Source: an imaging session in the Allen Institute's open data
# The inhibitory cells that wait: rest, blank screens and missed changes in upper visual cortex

When this mouse stopped running, most inhibitory neurons in its visual cortex faded within two seconds. A lull followed. Then, with the animal still motionless, a few dozen cells near the surface came on together, taking about eleven seconds on average to get halfway up. These cells kept a much longer record of movement than their neighbours did. In a still mouse they also answered pictures oddly, with a burst that came a third of a second after the picture had gone.

The session holds a second surprise. The mouse worked at its task for 24 minutes and then gave up. Its cortex went on signalling changes to each picture with a characteristic strength, and those strengths tracked which changes the mouse had reported while it was still trying.

## The circuit and the experiment

Cortical inhibition is divided among several families of neurons. It is known from other work that parvalbumin cells restrain the cell bodies of excitatory neurons and somatostatin cells restrain their dendrites. VIP cells mainly inhibit other inhibitory cells, above all somatostatin cells, which inhibit them in return. Layer 1, the outermost sheet, has its own inhibitory cells, including neurogliaform cells that spread slow inhibition over the tips of dendrites.

Here the calcium indicator jGCaMP8s was expressed in inhibitory neurons regardless of family, in a male mouse nearly five months old. Eight planes in primary visual cortex, each 400 µm wide and from 35 to 300 µm deep, were imaged 9.5 times a second for 75 minutes. They held 659 usable cells. Activity is given as the percentage rise in fluorescence over baseline (ΔF/F), and differences in percentage points. No cell's molecular identity is known.

The mouse was head-fixed on a running disc. One of eight natural pictures flashed for a quarter of a second every three quarters of a second, and the task was to lick for water when the picture changed. Occasionally a flash was left out. By the usual protocol, these pictures were a second set, met only recently but no longer new. Five minutes of blank grey screen came before and after the hour of flashes, and a short film ended the session.

In its first 24 minutes, the working period, the mouse reported 37 of 128 changes and none of 19 sham changes, and was moving a quarter of the time. After quitting it reported 2 of 212 and was moving 60% of the time. Every report was logged as rewarded, yet 22 of the 39 drew no further lick and none more than three. Either the sensor missed the drinking or the mouse got little water, which could be why it quit. No pupil or eye measurements were available, so statements about arousal are inferences.

Three descriptive names will help. "Rest cells" (37) were less active during running, with a correlation to speed below −0.2. Of the remainder, "gap cells" (307) rose when a flash was left out, and "picture cells" (157) fell. The other 158 did neither reliably. The groups are regions of a continuum.

## Rest cells return slowly, and together

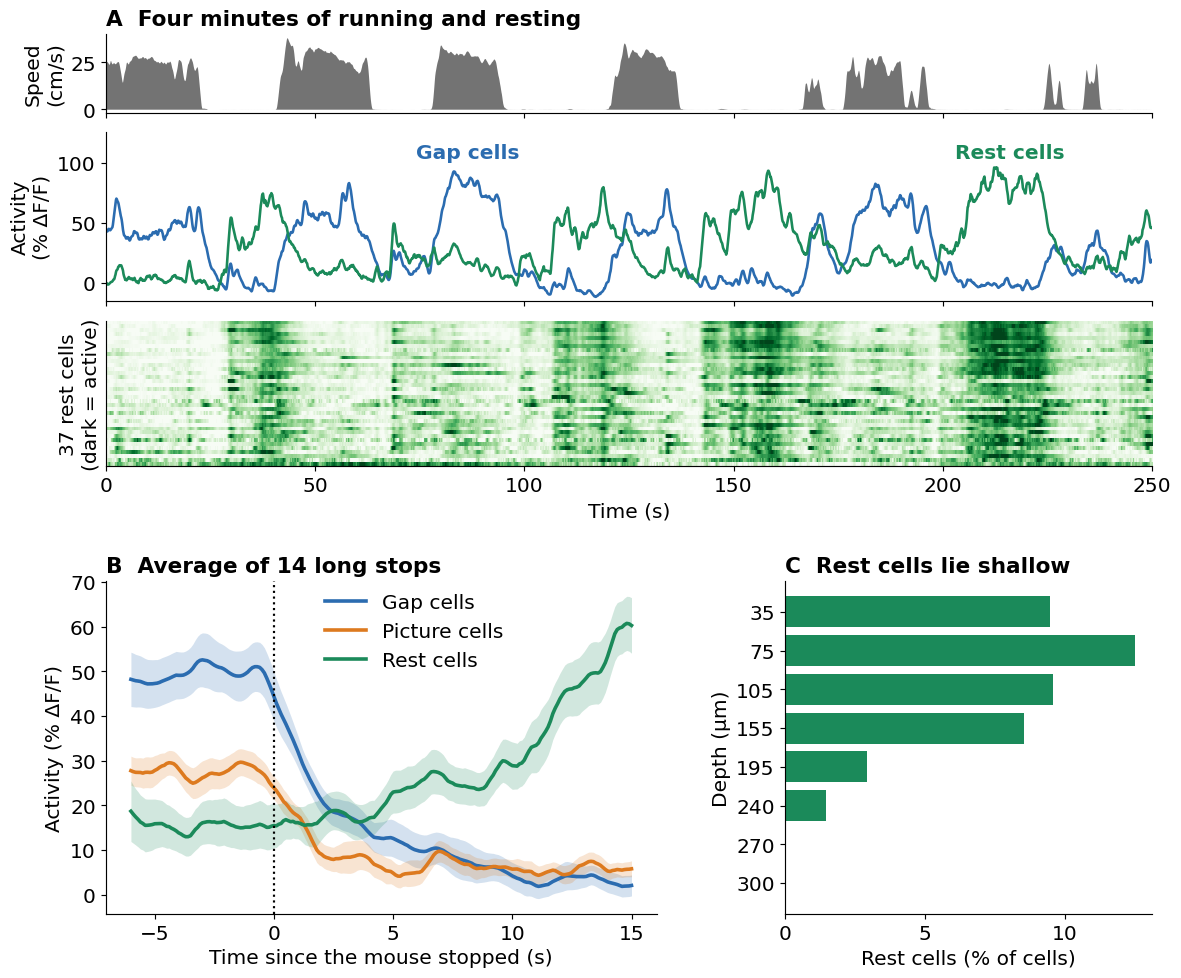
Running raised the activity of 503 cells, 76% of the population, as expected for inhibitory neurons in this area (Pakan et al., 2016). The rest cells that went the other way were almost all shallow (panel C). They made up 34 of the 338 cells down to 155 µm, or one in ten, but only 1 of the 253 cells at 240 µm and below.

They were no simple mirror image of the majority. Across 14 stops that followed sustained running and lasted at least 15 seconds, all after quitting, picture cells completed half their fall in 1.2 seconds and gap cells in 1.5 seconds (panel B). Rest cells at first did nothing. They stood at 16% during the run and 18% three seconds after it. By 12 to 15 seconds they had reached 52% and were still climbing. They rose in 12 of the 14 stops, after waits of roughly 3 to 14 seconds. For a few seconds after a typical run, then, all three groups were low at once.

Each group followed movement over its own span of time. Picture cells best matched running averaged over the last quarter of a second, gap cells over the last 2 seconds, and rest cells over the last 12 seconds (correlation −0.76). This ordering held in each half of the task separately. Brief shuffles of the feet, mostly in the working period, had a shorter effect: rest cells fell by about 20 points and recovered within four or five seconds.

A slow indicator could prolong a fall, but neither it nor a shift of the brain during running would easily produce a late rise. Blood flow should affect the surrounding tissue too, yet that tissue brightened with running while 33 of the 37 rest cells dimmed even in their uncorrected fluorescence. In the last ten minutes, which played no part in selecting them, 35 of the 37 again varied inversely with speed.

Rest cells also acted as a unit. In single pauses they often came on in abrupt, shared steps (panel A). After allowing for recent running and the picture on show, the typical pair still correlated at 0.42. That exceeds gap cells (0.26) and picture cells (0.16) as a whole, although the 37 strongest gap cells were just as closely tied (0.43). Rest cells more than 250 µm apart correlated at 0.38, whereas a rest cell and a cell outside the group correlated at only 0.10. A common input spanning the field, or electrical coupling among the cells, could do this.

What holds them back? Cholinergic axons in cortex stay active throughout a run and decay slowly afterwards, along with the pupil (Reimer et al., 2016). Inhibitory subtypes that prefer rest tend to express more of the inhibitory muscarinic receptors for acetylcholine, and they include a neurogliaform subtype and a putative layer 1 VIP type (Bugeon et al., 2022). My guess is that rest cells belong to such a type and are released only when acetylcholine has ebbed. Gap cells might also inhibit them, but gap cells lose most of their activity well before rest cells rise.

Two observations limit this reading. Rest cells did not foretell lapses: they were equally active before reported and missed changes (56% and 55%). Nor was stillness always enough. They stayed near 10% through the mostly short pauses on the final blank screen, although they reached 43% during stillness on the first one. Visual input, or some part of arousal that the disc does not reveal, probably also matters.

## In a still mouse, pictures have an echo

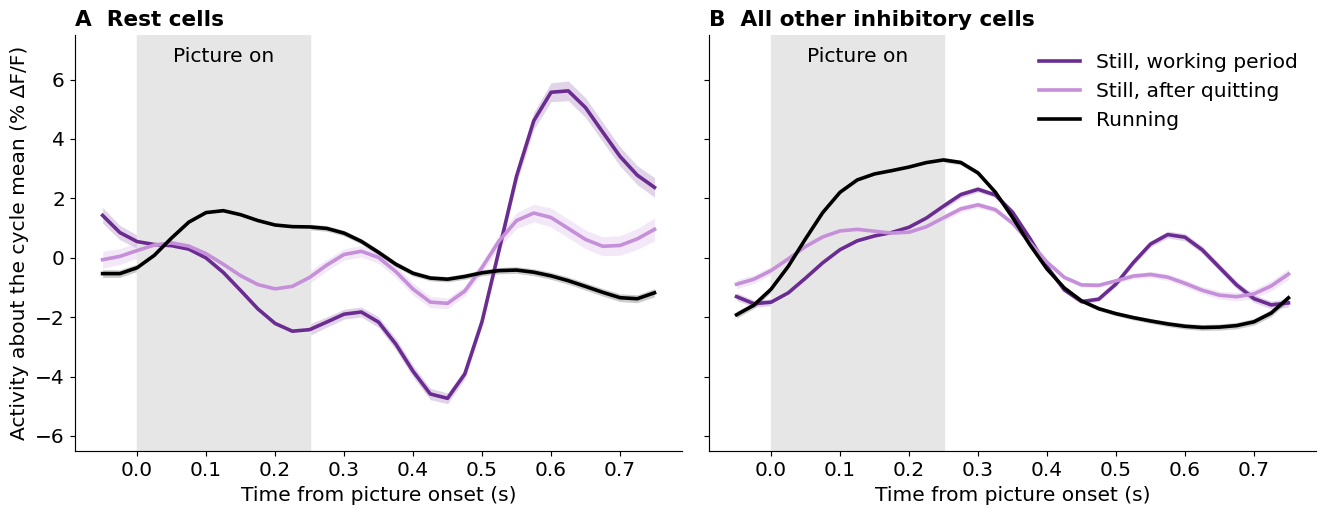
A flash produced a broad wave of activity in the population, with crests near 0.1 and 0.3 seconds, just after the picture came on and went off. During stillness a third crest followed at 0.6 seconds, when the screen had been blank for a third of a second. This echo was reliable in 361 cells (55%) during stillness and in only 19 (3%) during running. It appeared in 80% of cells in the shallowest plane and 47% of those in the deepest three. The surrounding tissue echoed too, and discounting its light in full leaves about 240 cells.

For rest cells the echo was the main response to a repeating picture, and 33 of the 37 had it. While the mouse was working and still, they sank during and after the picture, reached a trough at 0.45 seconds, and then jumped by 9.6 points within 0.13 seconds. Other cells rose by 2.3 points on average. During running, the rest cells' jump was 0.2 points.

The echo needed a picture. It vanished after omitted flashes (−0.4 points), so it was not anticipation of the next beat. It occurred away from any licks and was undiminished when the disc was essentially motionless. In rest cells it was about 3.5 times as large in the cell body as in the surrounding tissue, against only 1.3 times in other cells.

It also faded over the session, from 12 points in the first five minutes to an average of 3 after the mouse quit. The difference remained when rest cells were equally active to begin with (10 against 4 points), though elapsed time and lost motivation cannot be separated here.

Electrical recordings have shown that visual stimuli can set off 3 to 5 Hz oscillations in this area (Einstein et al., 2017), and that familiar stimuli are especially effective at evoking such rhythms (Gao et al., 2021). The echo may be one cycle of that oscillation, a rebound after shared inhibition that recruits rest cells most strongly. The three crests are suitably spaced, but the flash itself probably sets the interval between the first two. A delayed response to the picture's disappearance would look similar, and this session, with a single flash duration, cannot tell the two apart.

## Gap cells report a blank screen

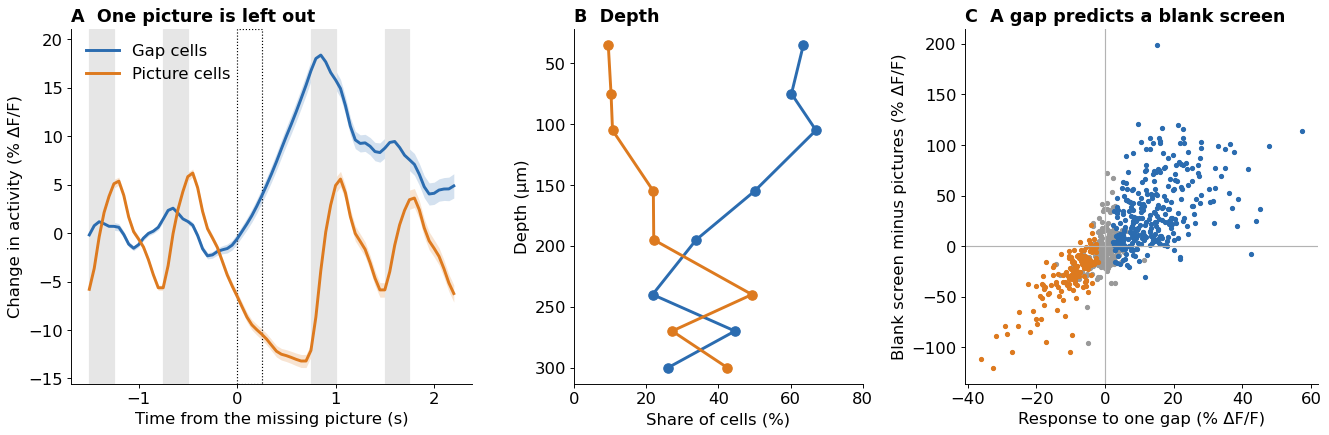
When a flash was left out, gap cells climbed steadily until the next picture arrived, ending 14 points above their usual level. Picture cells fell by 10 points (panel A). Each cell's response was highly repeatable, with a correlation of 0.97 between alternate omissions, and the mouse's average speed did not change.

The balance shifted with depth (panel B). In the top 105 µm, 64% of cells were gap cells and 10% were picture cells. At 240 µm and below the shares were 32% and 39%. The exact shares depend on how light from surrounding tissue is discounted, but the gradient survived without that correction.

Ramping during omissions is a known property of VIP cells viewing familiar pictures (Garrett et al., 2020), and it is tempting to call it a signal of violated expectation. This session favours something plainer. The climb began before the missing picture was due and passed through that moment without a jump. More tellingly, a cell's response to one missing flash predicted its behaviour during the final five minutes of blank screen, when no picture was coming (rank correlation 0.82; panel C). At similar running speeds, gap cells rose from 46% during the flashes to 81% on the blank screen, and were still at 70% in its last minute. Picture cells dropped from 40% to 11%. The same relation held in reverse when the flashes first began and the mouse was still (0.80).

An omission thus reveals the first moments of a lasting state. The likely mechanism is release from inhibition. On this account pictures drive the deeper picture cells, plausibly somatostatin and parvalbumin neurons, which hold gap cells down until the pictures stop. VIP and somatostatin cells are known to have complementary preferences for weak and strong contrast (Millman et al., 2020). Gap cells, however, made up nearly half of this population and dominated layer 1, so they probably include other families besides VIP.

The opening blank screen fits less well. For its first 40 seconds or so, gap cells sat at only 7% although the mouse was running, and they took a minute or two to come up to about 60%. What the screen and pupil were doing then is unknown.

## The ramp grew with running and did not need the task

If the ramp served the task, it should have been strongest while the mouse was working. It was only 5 points when the mouse was still and working (40 omissions). It was 14 points when the mouse was still after quitting (36 omissions; p < 0.01 for the difference). During running it was large in both periods, 23 points before quitting and 19 after.

The ramp therefore needed neither licking nor reward. Nor was quitting clearly what released it: in stillness it had already grown from 2 points in the first 12 minutes to about 9 in the next 12, while the mouse was still working. A simple account is that movement and arousal supply the excitation, and the pictures decide whether gap cells can express it. Early stillness, with its strong echo and weak ramp, may have been a state of low arousal, even though the mouse made most of its reports then. Growing familiarity could also have strengthened the ramp.

## The size of the change signal tracks what the mouse reported

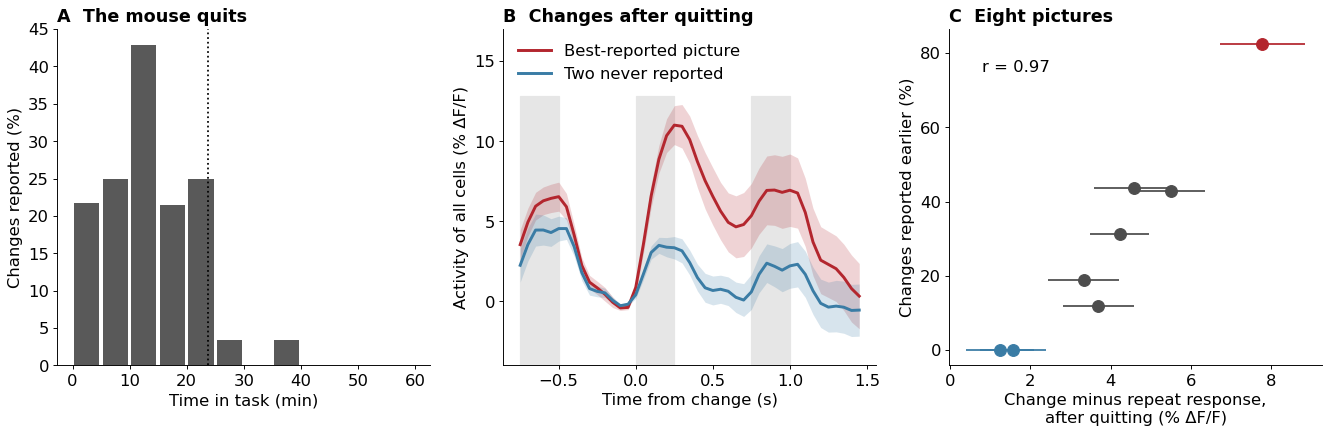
The mouse was very uneven across pictures. While working, it reported 14 of 17 changes to one picture and none of 32 changes to two others. The remaining five fell between 12% and 44%.

Those differences were visible in the cortex long after it quit. Consider the extra response of the whole population when a picture arrived as a change, compared with the same picture repeating. Across 208 late changes with no licking, this extra response was 7.8 points for the best-reported picture and 1.3 and 1.6 points for the two never reported. Over all eight pictures it correlated with the earlier report rate at 0.97 (panel C; p < 0.001), or 0.92 without the best picture. With only eight pictures, and several measures to choose from, that figure is probably flattering. Resampling the trials gives 0.68 to 0.97, and comparing each change with the flash just before it gives 0.8.

The response to a repeating picture was unrelated to report rate (0.07). The total response to a change was related (0.77), so sheer visual drive may contribute. The extra response tracked reports separately during running and stillness (about 0.8 in each), and after allowing for speed and the preceding picture.

The cortex carried the identity of the pictures that the mouse ignored. From the pattern across cells, a classifier tested on unseen trials named the new picture on 90% of changes, where chance is 12.5%. It was right on 31 of the 33 early changes to the two never-reported pictures, one of them a free-reward trial. What those pictures lacked was a surge. Late in the session their arrival evoked 3.0 points, about the same as an ordinary repeat (3.2).

My guess is that this mouse licked when total activity jumped above its recent level, and made little use of which cells were active. In keeping with that, reported changes evoked 4.1 points more than missed changes to the same picture, before the first lick, although preparation to move could contribute. The surrounding tissue showed the same relation, so the inhibitory cells may simply be a good gauge of pooled excitation.

## Adaptation takes one flash, and running partly offsets it

A change evoked a larger response than the preceding repeat in 478 cells and a smaller one in just 2. The population response was 7.9 points on the change, 2.2 on the next flash, and near 3 thereafter. Picture cells kept about half their response on repeats, while gap cells lost almost all of theirs. Rapid depression of picture-specific excitatory input is the likely cause.

Over the hour, the change response slipped from 9.5 points in the first quarter to 6.8 in the last. Responses to repeats during running fell in similar proportion, from 6.1 to 4.1, so the loss may be general, whether from habituation or from the focal planes drifting by 5 to 15 µm. The mouse's reports fell almost to zero while most of the change signal remained, so the decision to quit was probably made elsewhere.

Running tripled the response to repeats, from 1.4 to 4.2 points, and altered the response to changes much less. Even so, a repeating picture could be identified from the cells' activity on 97% of still flashes against 99% of running ones (89% and 98% after quitting).

## Two cells at the extremes

The cell that gained most from the blank screen was a gap cell in layer 1, 35 µm deep. Its response to a single omission was an unremarkable 15 points. Yet when the flashes ended it climbed for several seconds and averaged 210% over the blank period, against 24% during the task. It fell to half that level within a second of the film starting.

Nine cells in ten had reliable preferences among the repeating pictures, but mostly weak ones: identity explained about 5% of the flash-to-flash variation in the typical cell's activity. It explained more than a fifth in only 21 cells. In one picture cell at 105 µm it explained 36%, with activity of 95% for its best picture and 8% for its worst. Such a cell presumably samples a narrow set of excitatory neighbours. In this one mouse these were the exceptions, in a population governed mainly by whether anything was on the screen, whether it had just changed, and how long ago the animal had last moved.

